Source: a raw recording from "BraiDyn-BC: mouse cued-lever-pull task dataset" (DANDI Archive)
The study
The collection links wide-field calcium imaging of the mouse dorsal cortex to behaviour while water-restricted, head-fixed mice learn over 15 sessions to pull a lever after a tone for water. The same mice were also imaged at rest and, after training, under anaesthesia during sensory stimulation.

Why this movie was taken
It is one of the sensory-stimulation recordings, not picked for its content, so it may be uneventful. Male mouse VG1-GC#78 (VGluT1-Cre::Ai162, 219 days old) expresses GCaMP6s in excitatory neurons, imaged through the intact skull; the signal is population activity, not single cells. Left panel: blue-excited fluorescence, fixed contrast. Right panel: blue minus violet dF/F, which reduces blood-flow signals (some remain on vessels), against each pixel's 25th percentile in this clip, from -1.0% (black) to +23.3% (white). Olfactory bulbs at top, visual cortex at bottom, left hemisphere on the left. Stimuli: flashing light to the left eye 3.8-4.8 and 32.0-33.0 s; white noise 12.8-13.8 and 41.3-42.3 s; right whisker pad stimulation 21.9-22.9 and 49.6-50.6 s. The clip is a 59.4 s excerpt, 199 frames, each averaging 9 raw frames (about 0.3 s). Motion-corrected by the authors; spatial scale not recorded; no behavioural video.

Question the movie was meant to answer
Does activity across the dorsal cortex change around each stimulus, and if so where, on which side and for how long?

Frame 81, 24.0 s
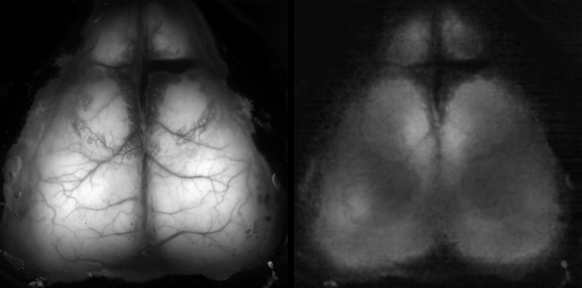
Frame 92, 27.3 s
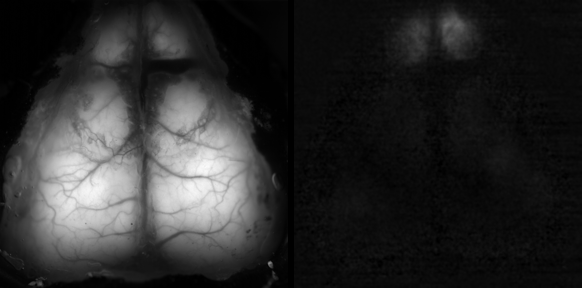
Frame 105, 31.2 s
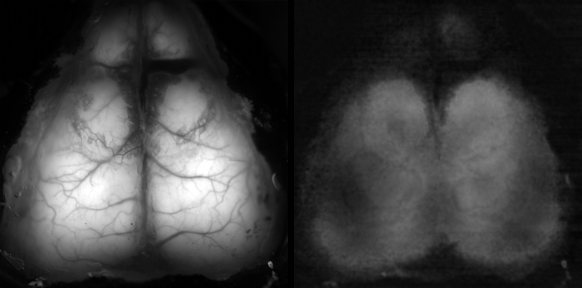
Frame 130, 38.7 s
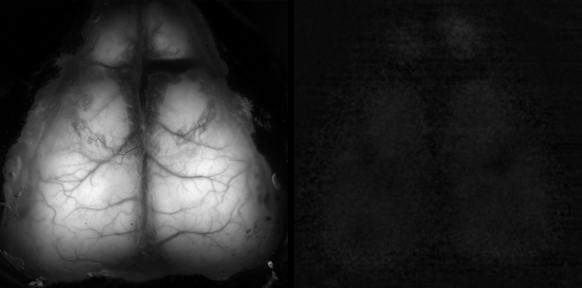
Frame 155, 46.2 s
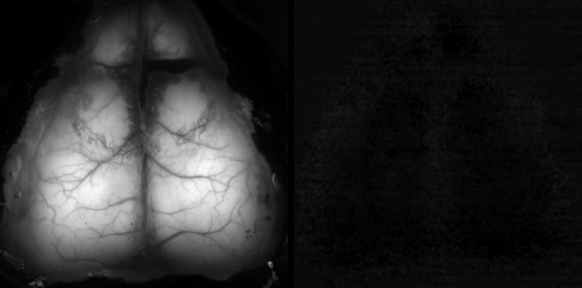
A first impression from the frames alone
Whisker stimulation is twice followed by a slow, strong olfactory bulb activation that outlasts the cortex; comparable spontaneous bursts are not. Seen: the bulbs brighten within about 1 s of both right-whisker stimuli. They reach about 7% and then about 14-17%, and stay raised when the cortex is nearly silent (27.3, 55.8-59.4 s). Strong spontaneous bursts (13.2, 35.1, 47.7 s) change them by only a few percent. The notes report the same rise in the uncorrected fluorescence, so delayed blood flow is unlikely. Inference: the link is to the stimulus rather than to cortical up states, through altered breathing, nasal airflow (including air from the stimulator), an odour in that air, or arousal. The second response is larger although it follows a spontaneous burst. Only two trials.

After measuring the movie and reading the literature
Whisker stimulation followed by slow olfactory bulb rise
In one anaesthetised mouse, both of two one-second whisker stimulations were followed by a calcium rise of many seconds in both smell centres (olfactory bulbs), whereas spontaneous cortical bursts were not; four stimulations in two other mice did not show it.

What counts against it comes first. The effect rests on 2 of 2 whisker stimuli in one mouse. It is absent in 0 of 4 complete trials of two other anaesthetised mice, the shift test gives only p of about 0.04 after the fact, and no cause could be tested: respiration, arousal, stimulator air and the violet channel are not in the movie.

Seen. Both bulbs brighten within about a second of each whisker stimulation, peak 3-5 s after it at about 5% and 11%, and remain raised while cortex is silent. None of four light or noise stimuli does this. Four cortical bursts without whisker stimulation, three as strong as or nearly as strong as the evoked ones, raise the bulbs by 2.4 points at most. Two of them ride on the falling first response, but removing that trend leaves 2.1 points at most. Away from whisker onsets no 5 s window rises more than 1.2 points.

Could processing have made it? Subtraction did not: blue alone shows the rise. Motion is below 0.05 px, and the baseline percentile matters little. Averaging 9 raw frames blurs onset by 0.3 s and puts the ripple discussed below at the sampling limit. Excerpting does matter: only two trials of a 15-minute session are shown, and the second response is cut before it ends.

Untested causes. Arousal is my leading guess at 30%. In this mouse bulb rises go with extra medial-frontal activity, and basal-forebrain stimulation excites bulb output cells for 2-35 s. But in the other mice that link is absent. Breathing is open: a bulb-only ripple near 1.66 Hz, probably breathing-locked because bulb neurons lock to sniffing, holds its phase through the second response, against a sizeable rate change there; yet it weakens by half at 54-57 s and reverses around the first stimulus. Odour or air from the stimulator remains possible: the record says vibration, the paper allows occasional puffs. Coincidence is about 25%.

The source paper maps only the first 2 s and describes cortex. The nearest work opened is PMC3778317, with direct brain stimulation instead of touch. What would be new is a touch-triggered bulb response, claimed for this one mouse only. The deciding test is to average the bulb over every whisker, light and noise trial in all mice, with the violet channel, at 30 Hz.

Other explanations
1. Coincidence with slow bulb fluctuation or drifting anaesthetic depth, about 25%. For: p only about 0.04; the other mice drift by 2-4 points without a stimulus lock; awake bulbs move by more than 10% without any whisker stimulus; the second response is twice the first. Against: both onsets fall within about 1 s of a stimulus, from a flat baseline (slopes 0.03 and 0.00 per s), and nothing else in the clip exceeds 1.2 points.
2. Odour or air from the stimulator, about 20%. For: a lingering odour fits a slow bilateral rise; air puffs were occasionally used. Against: this file's description says vibration.
3. Changed breathing, about 20%. A bulb-confined ripple near 1.66 Hz, probably breathing-locked, keeps its sign through the second response (windows -0.27, -0.24, -0.18, -0.14, -0.27); a simulated 0.1 Hz change lasting 3-7 s, or a doubled ripple, would look different. Against this reading: the ripple dips by about half at 54-57 s, which a 0.03 Hz change also gives; around the first stimulus it reverses sign (-0.07, +0.28, then -0.21), so breathing may have changed there; it lies at the sampling limit and was never checked against respiration.
4. Blood flow, motion or cortical scatter, under 5% for the late phase. Violet is not in the movie, so it was not tested directly.

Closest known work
Nearest, opened at passages: PMC3778317. Electrical stimulation of the diagonal band raises mitral/tufted firing for 2-35 s in urethane-anaesthetised mice. Same structure and time scale; differs in direct brain stimulation, single units and no touch. Left as new: a possible touch-triggered, bilateral, seconds-long bulb calcium rise, seen twice in one mouse.
Others:
- PMC7329849 (opened at passages): cholinergic axon activation in the bulb excites mitral/tufted cells without inhalation; not sensory-evoked.
- PMC4070488 (opened at passages): skin brushing activates the nucleus basalis in anaesthetised rats; the passages read do not cover the bulb.
- PMC7378796 (opened at passages): bulb neurons lock to sniffing, some mice under the same anaesthetic mixture; explains the ripple, not the rise.
- PMC3610170 (opened at passages): bulb odour responses differ between awake and anaesthetised mice; no touch.
- PMC9250522 (opened, little relevant text): odours alter barrel cortex, the opposite direction.
- PMC3398873 (opened, little relevant text), PMC3027679 (abstract only): nasal flow shapes bulb odour responses.

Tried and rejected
- Motion, correction, saturation, baseline choice: do not explain it.
- Scaling with cortical burst size: not seen.
- Replication in two anaesthetised mice: failed, although bulb rhythms of 1.37 and 1.12 Hz show that bulb signal is detectable there.
- Medial-frontal link: present in this mouse (r = 0.50), absent in the other two.
- Breathing proxy: the first simulation was badly normalised and discarded; a check is used. It argues against a sizeable rate change after the second stimulus only, not the first.
- An earlier draft said both rises in rec_16131031 had begun before the stimulus; the slope in the 3 s before the second is flat, so this holds only for the first.
- Ten searches of open papers found no whisker-evoked bulb calcium response.

